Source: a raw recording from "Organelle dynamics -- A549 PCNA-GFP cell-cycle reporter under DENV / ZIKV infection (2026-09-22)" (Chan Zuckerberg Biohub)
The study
A collection of live 3D recordings of A549 human lung adenocarcinoma cells with endogenously tagged PCNA-GFP, a cell-cycle reporter that marks DNA replication foci in S phase. Cells (70,000 seeded per well) were uninfected (well C2), or infected at MOI 5 with Dengue virus (C3) or Zika virus (C4), with 28 fields per condition, imaged on the mantis correlative label-free and light-sheet microscope.

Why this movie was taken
It is one of the Zika virus fields (well C4), not chosen for what it shows; it may be uneventful. Left panel: PCNA fluorescence (white), an archive projection that may not span the full cell depth, shown at gamma 0.55 with fixed contrast; the brightest parts can saturate. Right panel: label-free phase of the same field, one plane. 0.227 µm per pixel; 91 frames, 30 min apart, from 3 h to 48 h after infection. Virus was added before filming began. No channel reports which cells are infected. Bleaching, drift and focus are uncorrected. Fields of one well may overlap, so they are not independent replicates.

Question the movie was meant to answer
No specific question is stated for this field. In general, how do PCNA signal, cell-cycle behaviour and cell morphology in the Zika-exposed well behave over time, and do they differ from uninfected or Dengue-infected wells?

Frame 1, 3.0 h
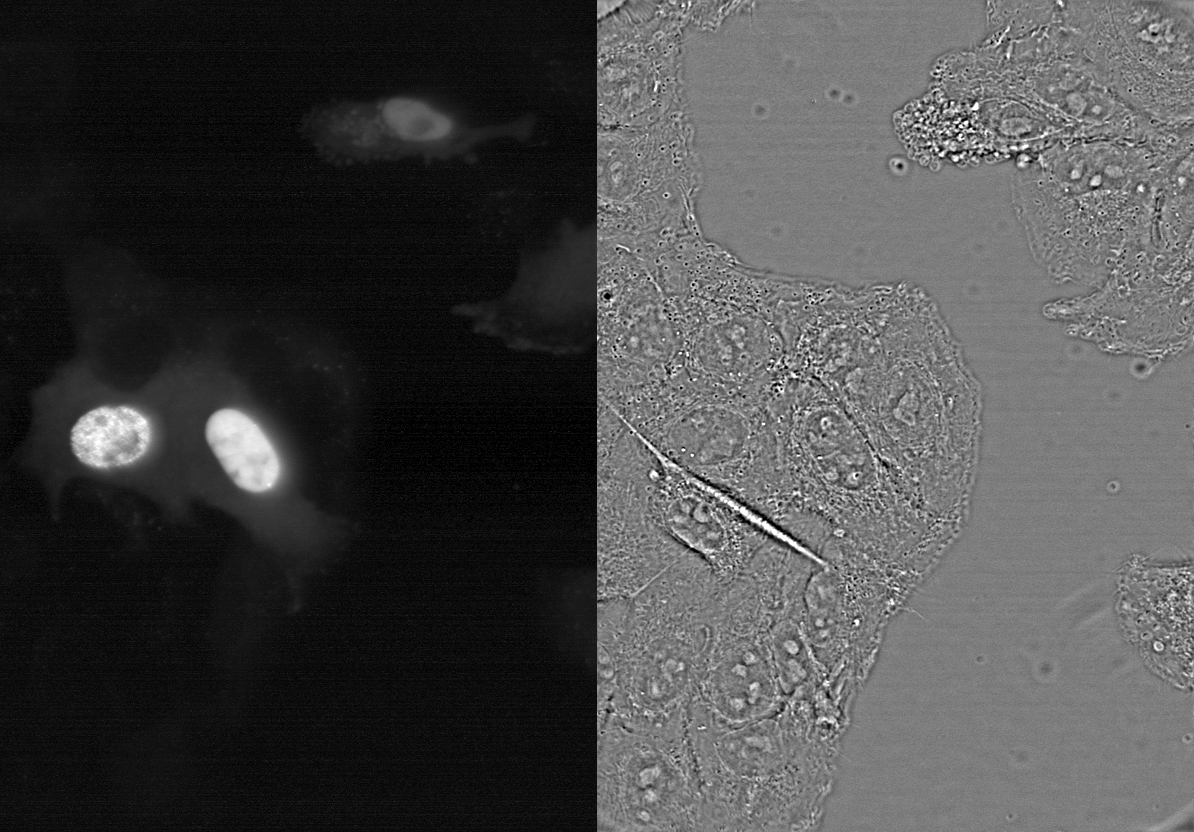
These are A549 lung carcinoma cells, growing as flat epithelial islands that spread into open substrate, and they have been exposed to Zika virus for 3 h. PCNA is the sliding clamp that tethers polymerases to DNA. It is diffuse in the nucleus in G1 and G2 but gathers at replication sites in S phase, so its pattern reports cell-cycle stage. Zika replicates on ER membranes in the cytoplasm, and in other studies it can slow cycling, trigger interferon responses, vacuolate the cytoplasm and kill cells over one to two days. This movie can show whether cells keep cycling, divide or die, but not which are infected.

Most cells in the islands have little or no detectable PCNA-GFP, so the tag is evidently expressed unevenly and only a few nuclei can be staged. One is replicating its DNA: fine PCNA foci fill it, suggesting early to mid S phase. Its neighbour holds PCNA evenly outside the nucleoli, with a single bright spot, fitting G1, G2 or the end of S. A dimmer cell at another island's edge has smooth nuclear PCNA and a cytoplasm packed with refractile granules or vesicles, perhaps stress that predates infection. The remaining cells are well spread with clear nucleoli and show no obvious viral damage, as expected this early.

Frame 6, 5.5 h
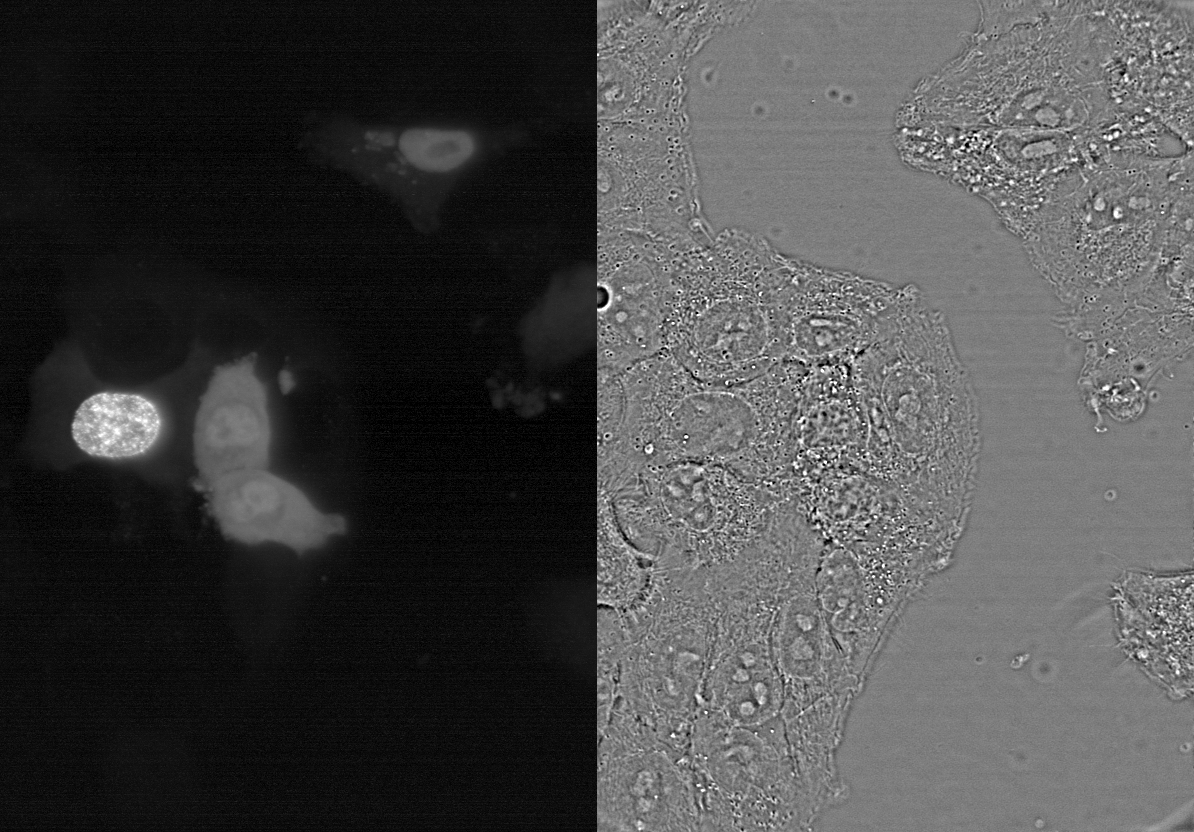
The cell with smooth nuclear PCNA completed mitosis, so it was in G2 at 3 h, and its single PCNA spot may have been a remnant of late replication. Its nucleus was still intact at 3.5 h. By 4.0 h it had rounded and the nuclear envelope had broken down, releasing PCNA through the whole cell except for a darker bar, the chromosomes aligned at metaphase. Two blebbing daughters had separated by 4.5 h, and they have since flattened. PCNA looks dim because it was diluted into the cytoplasm; at 5.5 h the daughter nuclei have only modestly regained it, probably because import is still under way in early G1.

The neighbour is still in S phase, with its foci now crisper across the whole nucleus. In the upper island, a PCNA-negative cell rounded, blebbed and respread, probably another division. Cells here can therefore still divide after virus exposure, although their infection status is unknown. The vesicle-filled cell has spread and looks less granular, which argues against imminent death.

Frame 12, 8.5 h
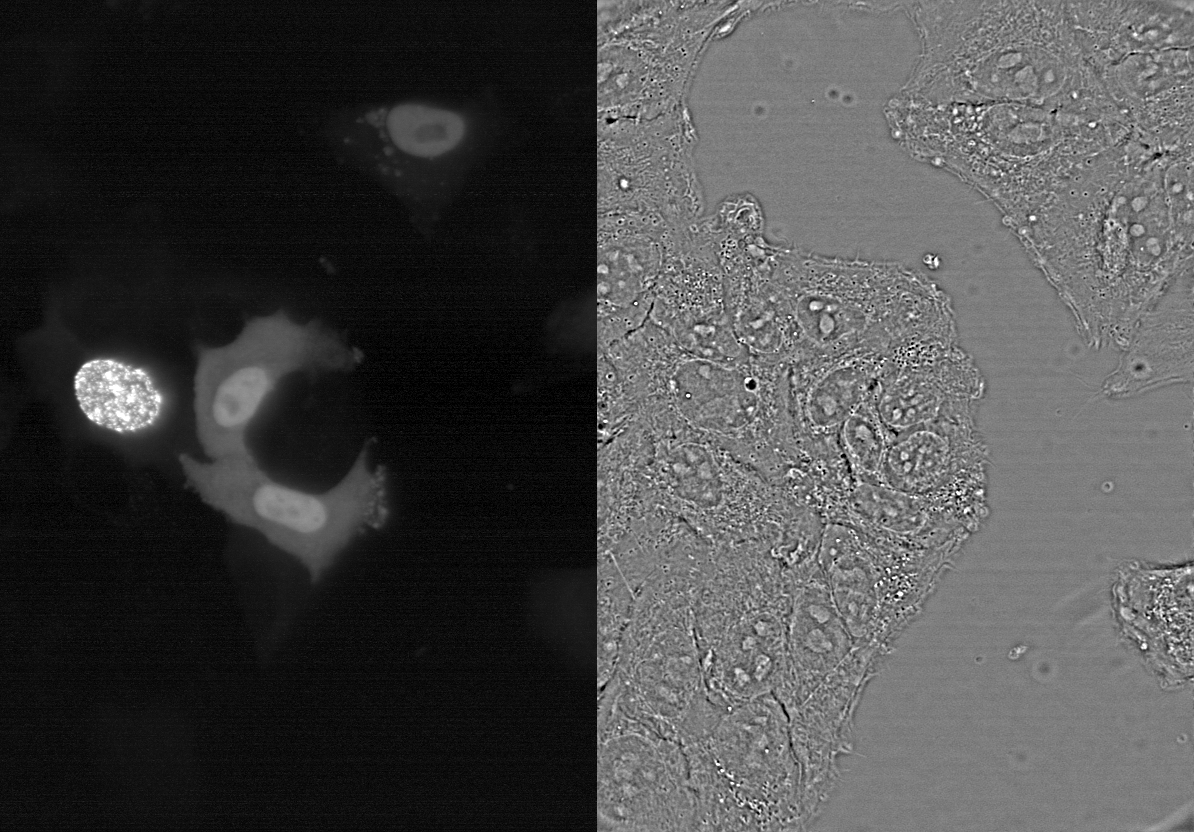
The two daughters are moving through G1: their nuclei gradually concentrate PCNA and now stand out clearly from the cytoplasm, with no replication foci. This supports slow re-import after mitosis, possibly with new synthesis, although much PCNA remains cytoplasmic 4 h after they separated. They have also spread and drawn apart, curving around PCNA-negative neighbours at the island edge, with small blebs or retraction remnants at their tips.

Inside that curve an edge cell divides almost without rounding. It has one large nucleus until 7.0 h, its nucleoli give way to condensed chromatin at 7.5 h, and two nuclei with fresh nucleoli lie side by side by 8.5 h. In the main island another PCNA-negative cell rounds at 6.0 h and becomes two granular cells by 6.5 h, also a division. Division is thus common here beyond the few tagged cells.

The replicating nucleus is still in S phase after at least 5.5 h. Its foci have become brighter, coarser and more discrete, with many at the nuclear rim by 8.5 h. This suggests a shift from early toward mid S, when peripheral heterochromatin typically replicates. The vesicle-filled cell keeps flattening, its nucleus broadening. Nothing here looks like viral damage.

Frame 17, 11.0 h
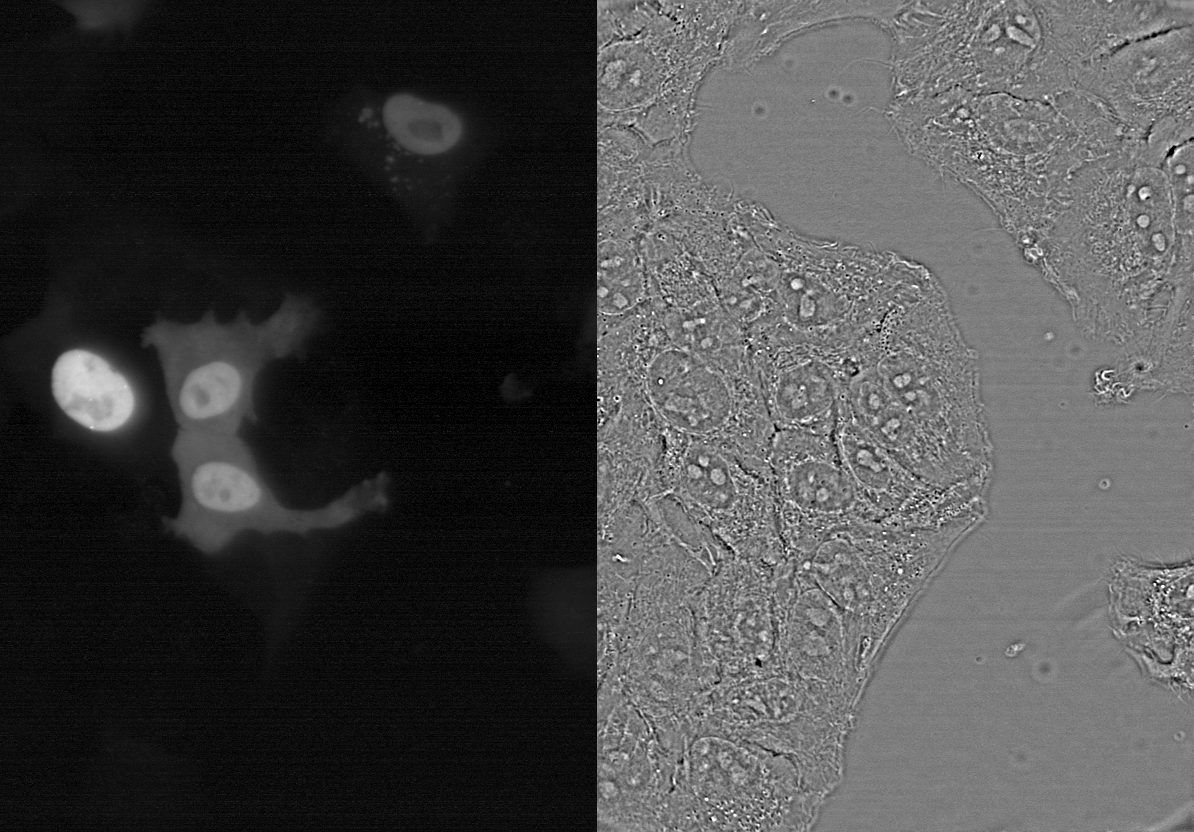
The replicating cell finishes S phase and enters G2. Its PCNA foci become fewer and more discrete until 10.0 h, then mostly disappear within 30 min; only scattered spots, many at the nuclear rim, remain at 10.5 h, and almost none at 11.0 h. The PCNA is not lost: it fills the nucleoplasm brightly outside the nucleoli, as expected when clamps are unloaded from completed DNA (in other work, by the ATAD5 complex). The nucleus keeps about the same area, roughly 240 µm², having enlarged earlier in S. S phase lasted at least 7 h, so this cell completed replication in the Zika-exposed well, with no sign of a block.

The two daughters remain in G1 about 6.5 h after separating, with no foci. Their nuclei are rounder and clearer against the cytoplasm, suggesting continued PCNA import or synthesis. Their bodies have moved back together, while one keeps a thin arm around its neighbours.

In the main island a PCNA-negative cell contracts at 10.0 h into an elongated shape with sharp, steep borders and a band of condensed chromatin across it, a metaphase plate. The borders soften at 10.5 h and flat cells occupy the site by 11.0 h, so it probably divided. The vesicle-filled cell still shows no foci.

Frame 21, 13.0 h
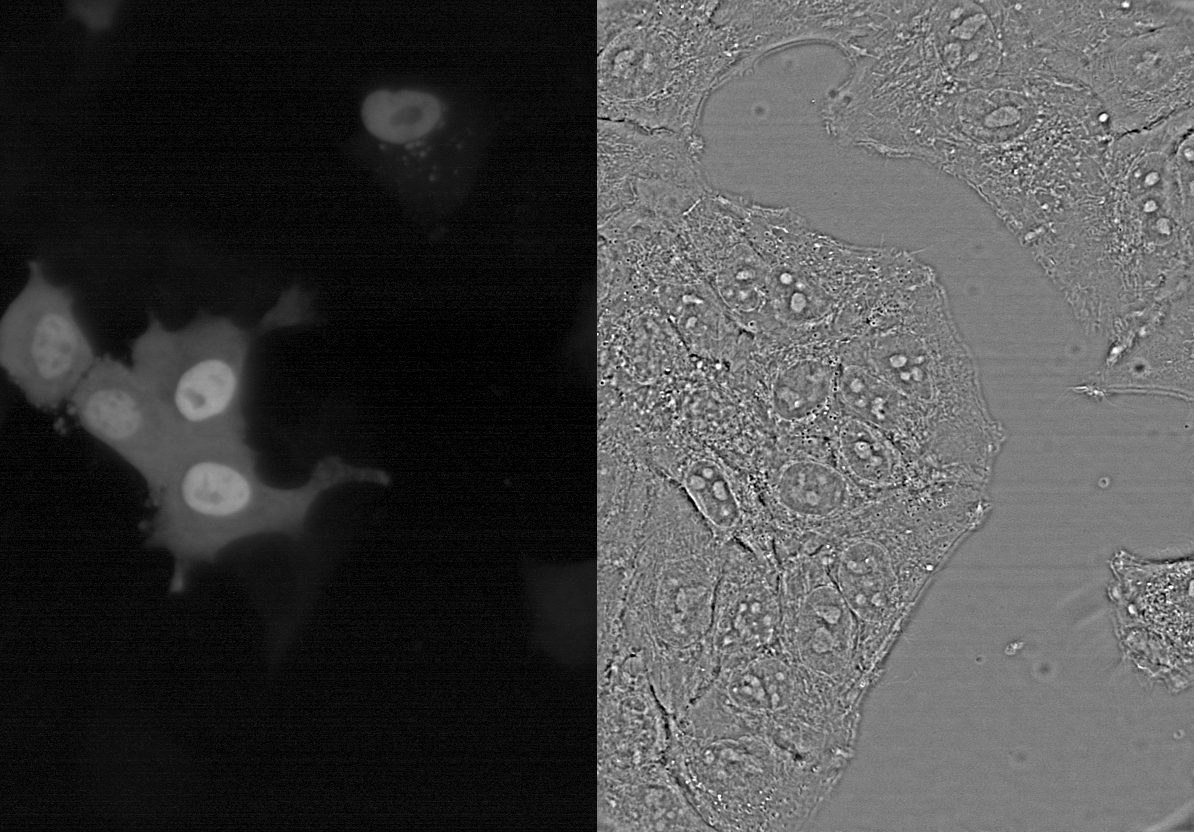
The former S-phase cell has now divided, so it went on from DNA replication through mitosis in the Zika-exposed well. It held bright, focus-free nuclear PCNA at 11.5 h. By 12.0 h it had rounded and released PCNA through the cell except for a darker bar, the metaphase plate. At 12.5 h two blebbing daughters had separated, and by 13.0 h both were respreading, with PCNA re-concentrating in mottled nuclei, where reforming nucleoli and decondensing chromatin probably exclude it. Only about 1–1.5 h passed between loss of most foci and envelope breakdown, a short visible G2 with no sign of a G2 arrest.

The earlier daughters, about 8.5 h after separating, hold more nuclear PCNA but no foci, so they are still in G1. Two compact, sharply bordered PCNA-negative cells at the main island's lower edge at 12.5 h flatten by 13.0 h, probably another division. The upper island's edge, after ruffling, spreads into the gap.

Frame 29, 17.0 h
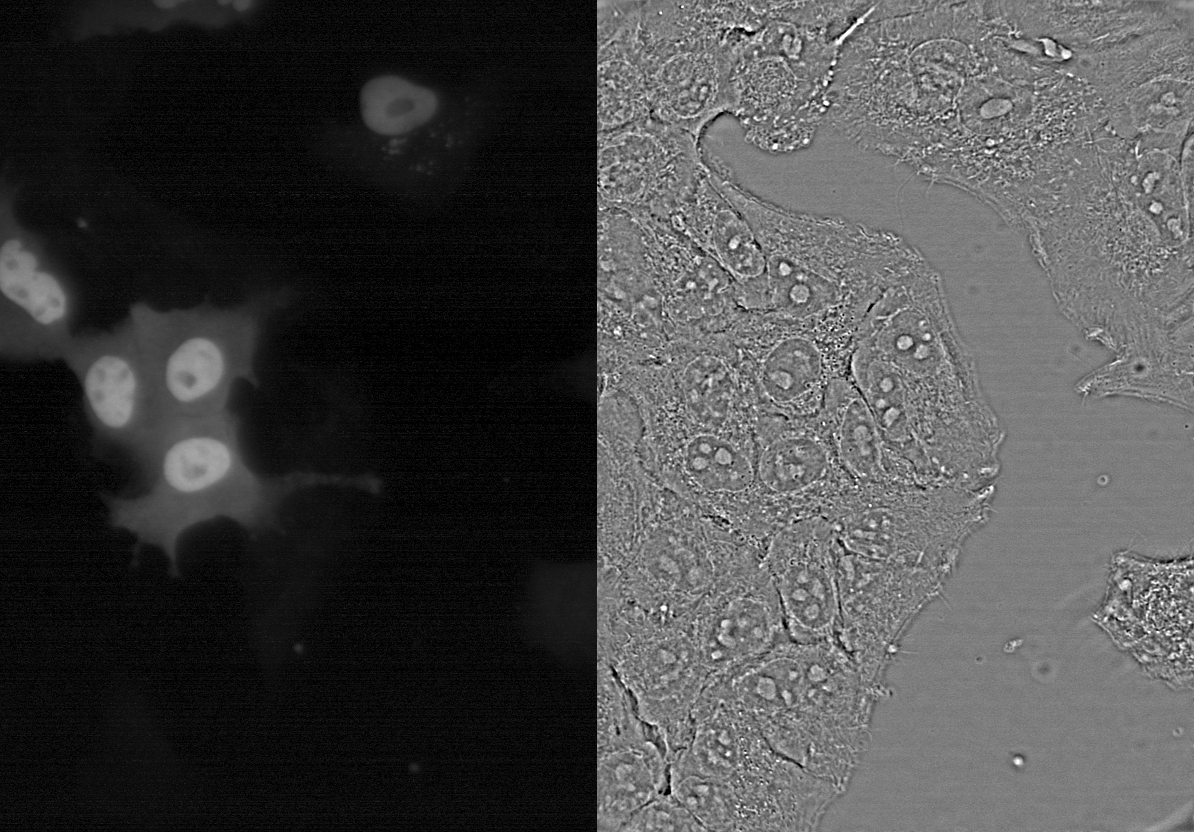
The newer daughters rebuild their G1 nuclei: about 4.5 h after separating, both concentrate PCNA around sharply excluded nucleoli, with most of the gain by 15.5 h and nuclear signal now close to that of the older pair. They show no foci, so neither has visibly begun replication. One migrates away from its sister, and by 16.5 h its nucleus is lobed and indented, probably squeezed between neighbours; an overlapping second nucleus is possible. The older daughters also lack foci about 12.5 h after separating, a longish G1 that need not involve Zika.

Meanwhile a cluster of PCNA-negative cells in the main island enters mitosis within an hour. At 14.0 h one has contracted around a bright metaphase plate and another has rounded near the lower edge. At 14.5 h two further cells, flat half an hour earlier, round at the free edge with condensed chromatin bars, anchored by retraction fibres. Flat cells have replaced all of them by 15.5 h, so most probably divided. Another cell rounds where the islands approach each other at 16.5 h, while an upper-island cell contracts and respreads with a granular, blebbing edge.

The smooth-PCNA cell of the upper island keeps cytoplasmic puncta, probably vesicles, since they lie outside the nucleus. I see no cell death.

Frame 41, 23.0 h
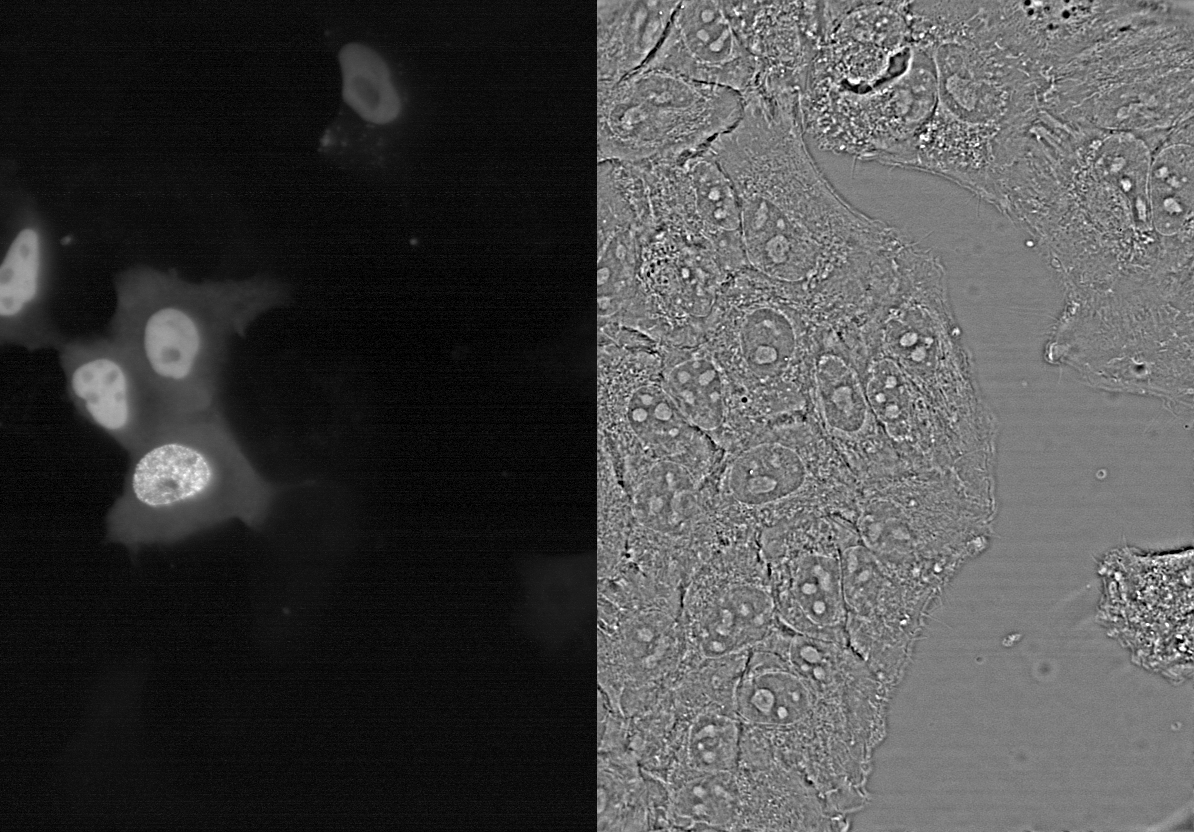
One of the older daughters crosses from G1 into S phase, while its sister does not. Its nuclear PCNA is still smooth at 17.5 h but gathered into bright replication foci by 18.0 h, about 13 h after the pair separated. The foci begin clumped around a dark nucleolus, then become finer and fill an enlarging nucleus by 20–23 h, with some at the rim. This suggests spreading origin activity in early to mid S. By 23.0 h the sister still lacks foci about 18.5 h after separation, as do the newer daughters after about 10.5 h. Sisters often differ in G1 length, so this need not reflect Zika.

The replicating cell also withdraws its long arm. The lobed nucleus smooths into a single elongated outline, supporting deformation rather than two overlapping nuclei.

In the upper island, a cell beside the smooth-PCNA cell condenses its chromatin at 17.5 h and rounds around a metaphase-like bar at 18.0 h, then flattens by 18.5 h, probably another division. Its neighbour behaves differently: this granular cell, with visible nucleoli, draws in through 19–20 h and leaves a low-density rim, then respreads by 21 h. Similar spaces open beside a granular upper-island cell at 22–23 h; vacuoles, intercellular gaps or early viral effects are possible. The islands spread together, closing one end of the gap. I see no clear death.

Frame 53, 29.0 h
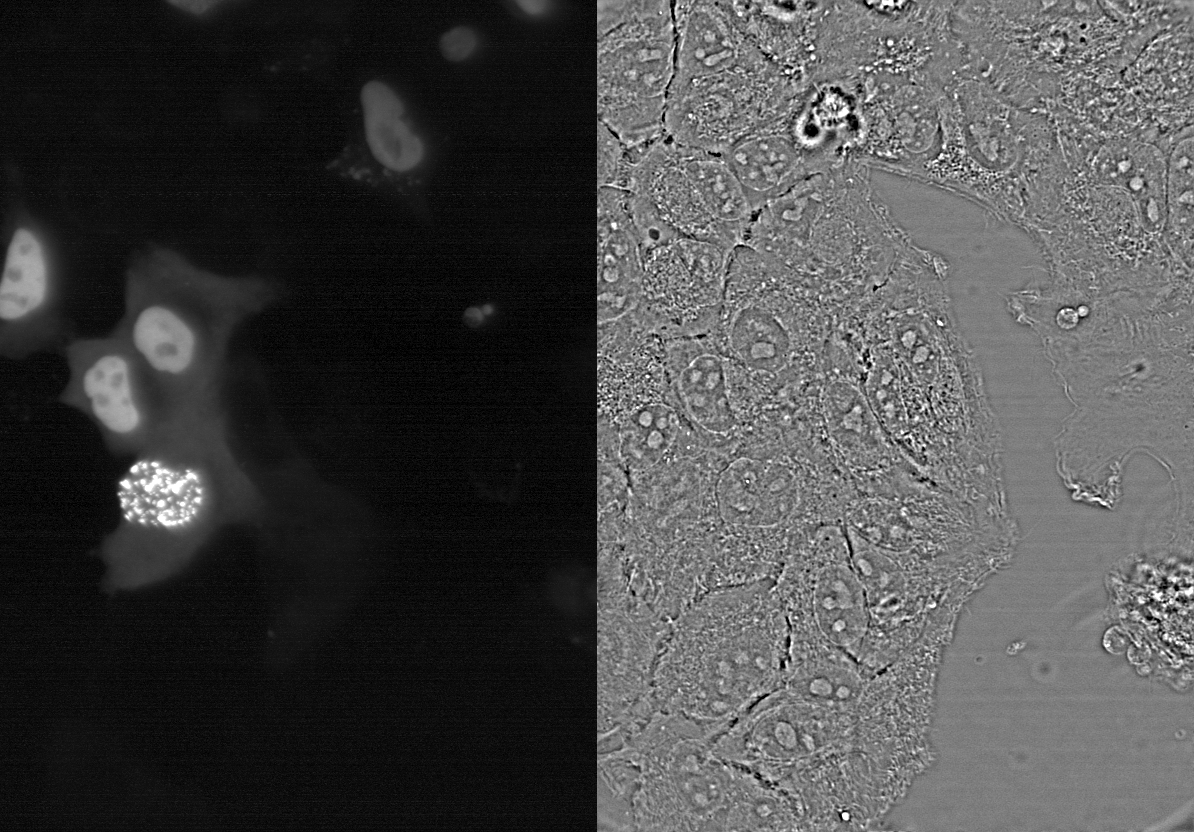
The replicating daughter progresses deeper into S phase, and its replication machinery regroups. Fine PCNA foci line the nuclear rim by 24 h, coarsen through 28 h and become large, very bright clusters at 29 h, with little diffuse PCNA between them. This fits mid to late S, when heterochromatin blocks replicate and more of the PCNA pool is clamped on DNA. It has been replicating for about 11 h, already longer than the observed part of the earlier cell's S phase; replication stress is possible, but late S is the simpler reading.

Its sister still shows no foci about 24.5 h after separation, nor do the newer daughters at 16.5 h. This suggests long G1 or arrest, though one cell in an uninfected well also showed smooth nuclear PCNA over a similar span, so virus is not needed to explain it.

The first probable deaths appear while division continues. The isolated granular cell across the gap contracts and blebs at 23.5 h and never respreads. Where the islands meet, a granular cell blebs at 28.5 h and is a compact refractile body at 29.0 h. Between these, a main-island edge cell loses its nucleoli, contracts around condensed chromatin at 26.5 h and is replaced by two nuclei by 28.0 h, a probable division. A granular neighbour sits in a ring of low-density spaces from about 25.5 h, and an edge cell's cytoplasm becomes more granular; viral remodelling is possible but unproven.

